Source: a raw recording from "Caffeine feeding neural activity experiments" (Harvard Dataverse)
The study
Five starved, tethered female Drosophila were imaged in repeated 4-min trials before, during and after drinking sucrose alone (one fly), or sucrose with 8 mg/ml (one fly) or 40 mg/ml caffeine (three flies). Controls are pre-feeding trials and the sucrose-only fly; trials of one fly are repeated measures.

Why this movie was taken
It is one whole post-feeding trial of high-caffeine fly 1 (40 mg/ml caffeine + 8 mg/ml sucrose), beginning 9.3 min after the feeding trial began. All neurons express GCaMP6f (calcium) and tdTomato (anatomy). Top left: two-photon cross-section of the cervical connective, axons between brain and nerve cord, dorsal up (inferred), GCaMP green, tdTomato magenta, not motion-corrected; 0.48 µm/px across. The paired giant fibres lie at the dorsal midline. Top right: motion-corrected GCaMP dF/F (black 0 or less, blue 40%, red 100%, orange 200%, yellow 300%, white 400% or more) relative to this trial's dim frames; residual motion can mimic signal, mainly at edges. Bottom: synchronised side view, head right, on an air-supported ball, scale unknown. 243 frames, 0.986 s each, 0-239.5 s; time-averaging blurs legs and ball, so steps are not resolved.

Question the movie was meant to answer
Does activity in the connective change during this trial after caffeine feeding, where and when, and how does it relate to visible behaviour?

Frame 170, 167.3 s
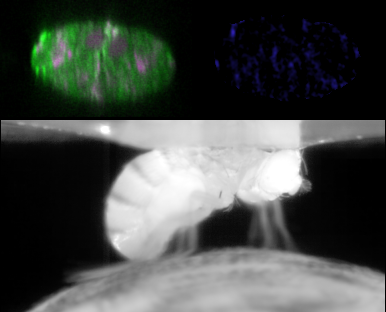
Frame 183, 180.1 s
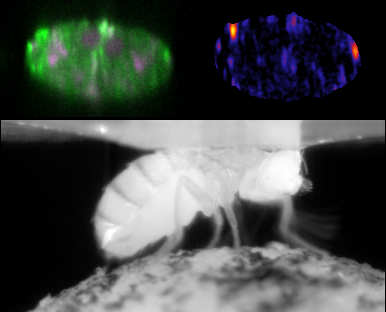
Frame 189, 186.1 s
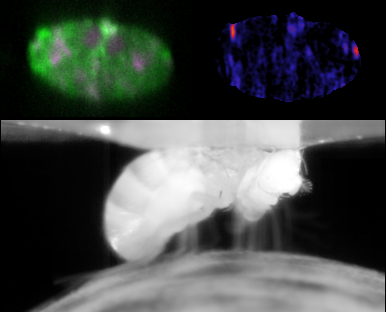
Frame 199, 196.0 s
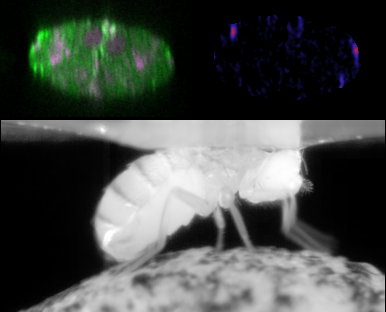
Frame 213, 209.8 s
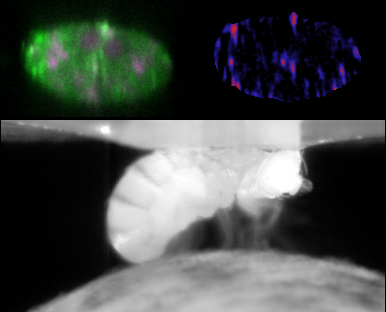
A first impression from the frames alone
A probable left-right axon pair carries a slow signal that builds late in runs and outlasts movement. Seen: both spots climb from about 175 s, the dorsolateral one from 10% to 150% dF/F by 180.1 s. They then decline through a full stop while the rest of the connective is nearly silent. After 26.7 s the decline took about 7 s, but after 17.8 s only about 3 s. The two spots sit at unequal heights, but the giant fibres are tilted in the same sense, so a rolled section could explain that. Inference: decay that varies from one episode to the next suggests activity continuing after the action (a state, effort or body-feedback signal) rather than indicator clearance alone. Edge motion may add to it.

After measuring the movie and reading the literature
Paired neck-nerve spots fade late at stops
In five recordings from three tethered flies, with or without caffeine, a matching spot on each side of the neck nerve brightens in step during some movement, and in 20 of 20 measurable stops it faded later than a spot at the dorsal midline, though not later than every other part of the nerve.

Two tests limit this finding. The slow fade is not unique to the two spots: ranked against every patch of the nerve, they are moderately slow in the main movie and the low-caffeine fly, but not in one sucrose trial. And they do not build late in runs; at 12 starts they rise like the dorsal midline.

What remains is real and repeatable. The neck nerve carries axons between a fly's brain and its nerve cord. In the main movie a spot on the left climbs from 7% to 163% dF/F between 175 and 180 s, with a spot on the right rim in step. Such a pair appears in five of five movies from three flies, including the sucrose-only fly (r 0.91-0.95), so caffeine is not needed. Only 0.01-0.8% of distant patch pairs match it, though in two flies the left partner was chosen after seeing the maps.

Motion is unlikely to be the cause. In the three movies tested, one per fly, green rises about 93-138% and red 7-33%. In the main movie the small red change has the slope of bulk tissue, as colour bleed-through would give; in the sucrose fly that match fails.

Of 34 stops, 22 began with the pair active. In the first still frame both spots kept more signal than the midline in 20 of 20 comparable stops. Against a central region the left did so in 18 of 21 and the right in 17 of 21; by the second frame 16 and 14 of 21. In sucrose 005 the second-frame comparison reversed, 1 of 5. Only three usable stops come from the main movie.

Firing is untested. GCaMP decays over about 1 s, axons clear calcium differently, and one-second averaging can stretch a fade by part of a frame, hide small movements and merge a stop with the movement before it. The dF/F scale is also clipped at zero, which can make weak regions seem faster. All regions share this processing, but clipping affects them unequally. The varying decay rests on few frames: the 7 s fall includes moving legs, and the 181 s stop lasts two frames.

The pair is nearly silent in 41 of 147 moving frames here, but in 0 of 103 in the low-caffeine fly. It need not track all movement, yet selectivity is not a general rule.

The source paper, in passages read, shows no such pair. The nearest opened paper reports identified axon pairs correlated above 0.9 in this nerve. What is new is a lateral, unidentified pair with a later offset than the midline.

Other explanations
1. Edge motion or focus, about 7%. Against: opposite edges in phase, 5 of 5 movies; red changes much smaller than green in 3 of 3 movies tested. For: mask edge; r 0.43-0.47 with horizontal shift; red is not flat (+7% to +33%), and in the sucrose fly its slope does not match bulk.
2. Same firing as other axons, slower clearance or saturation, about 45%. For: GCaMP decay about 1 s (PMC10076225, PMC9605690); median still-frame time constants 0.5-1.4 s; pair not extreme among patches. Against: same-stop midline always faster; the left spot can itself fall 0.59 to 0.10 in one frame.
3. Small movements in frames called still, or a stop beginning mid-frame, about 25% as contributor. Stillness is judged from 1 s ball blur; forelegs often move. The midline shares those frames but could track other movements.
4. Caffeine, under 5%: present in the sucrose-only fly.
5. General run, effort or arousal integrator, about 15%. Against: below 10% of peak in 41 of 147, 60 of 140, 35 of 144 and 12 of 144 moving frames. For: 0 of 103 in the low-caffeine fly.
6. Proboscis-integrating ascending neurons, about 5%: pair at 0 at about 202-206 s, while the supplied 204.9 s frame shows a possible proboscis.

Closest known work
Nearest: PMC6197219 (opened, passages). Left and right moonwalker ascending and descending axons correlate at r=0.96 and 0.93 in this nerve. Same: tightly paired axons, same view, behaviour-linked. Differs: identified lines, analysed pair dorsal; no slow offset in passages read. Left as new: an unidentified lateral pair in pan-neuronal data, in 3 flies, with later offset than the midline.
PMC9605690 (opened, passages): walking descending neurons dorsal, head-grooming pairs ventral, rest-encoding ones medial and at lateral extremities. Differs: this pair is active in movement.
PMC10076225 (opened, passages): ascending neurons encode walking and rest; some integrate proboscis extensions over more than 10 s. Differs: behaviour and timescale.
PMC10168698 (opened, passages): brain-wide calcium rises with walking, slightly slower than the walk. Differs: brain, not neck axons.
PMC11446846 (halting circuits): abstract only, not opened.

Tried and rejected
- tdTomato swings as the cause: not supported, green changes far larger in 3 of 3 movies tested, but bulk slope match fails in sucrose 004.
- Chance pairing: 0.01-0.8% of distant patch pairs match.
- Fade unique to the pair: rejected, mid to high percentiles only, low in sucrose 005.
- Late build-up in runs: not found over 12 starts.
- One leaky filter of ball movement and limb smear: 3 s, R2 0.36 in main; 1 s, R2 0.23 in the same fly's next trial; not a stable constant.
- Per-episode decay fits: most falls occur while the ball moves.
- Side-view prediction: left spot prefers 1-4 s lag in all movies, but midline and central regions prefer 0-3 s.
- Abdomen link as a general rule: left r -0.37 to -0.52 in four movies but 0.03 in sucrose 005; right weak in low caffeine (-0.21, p=0.22); several regions tested.

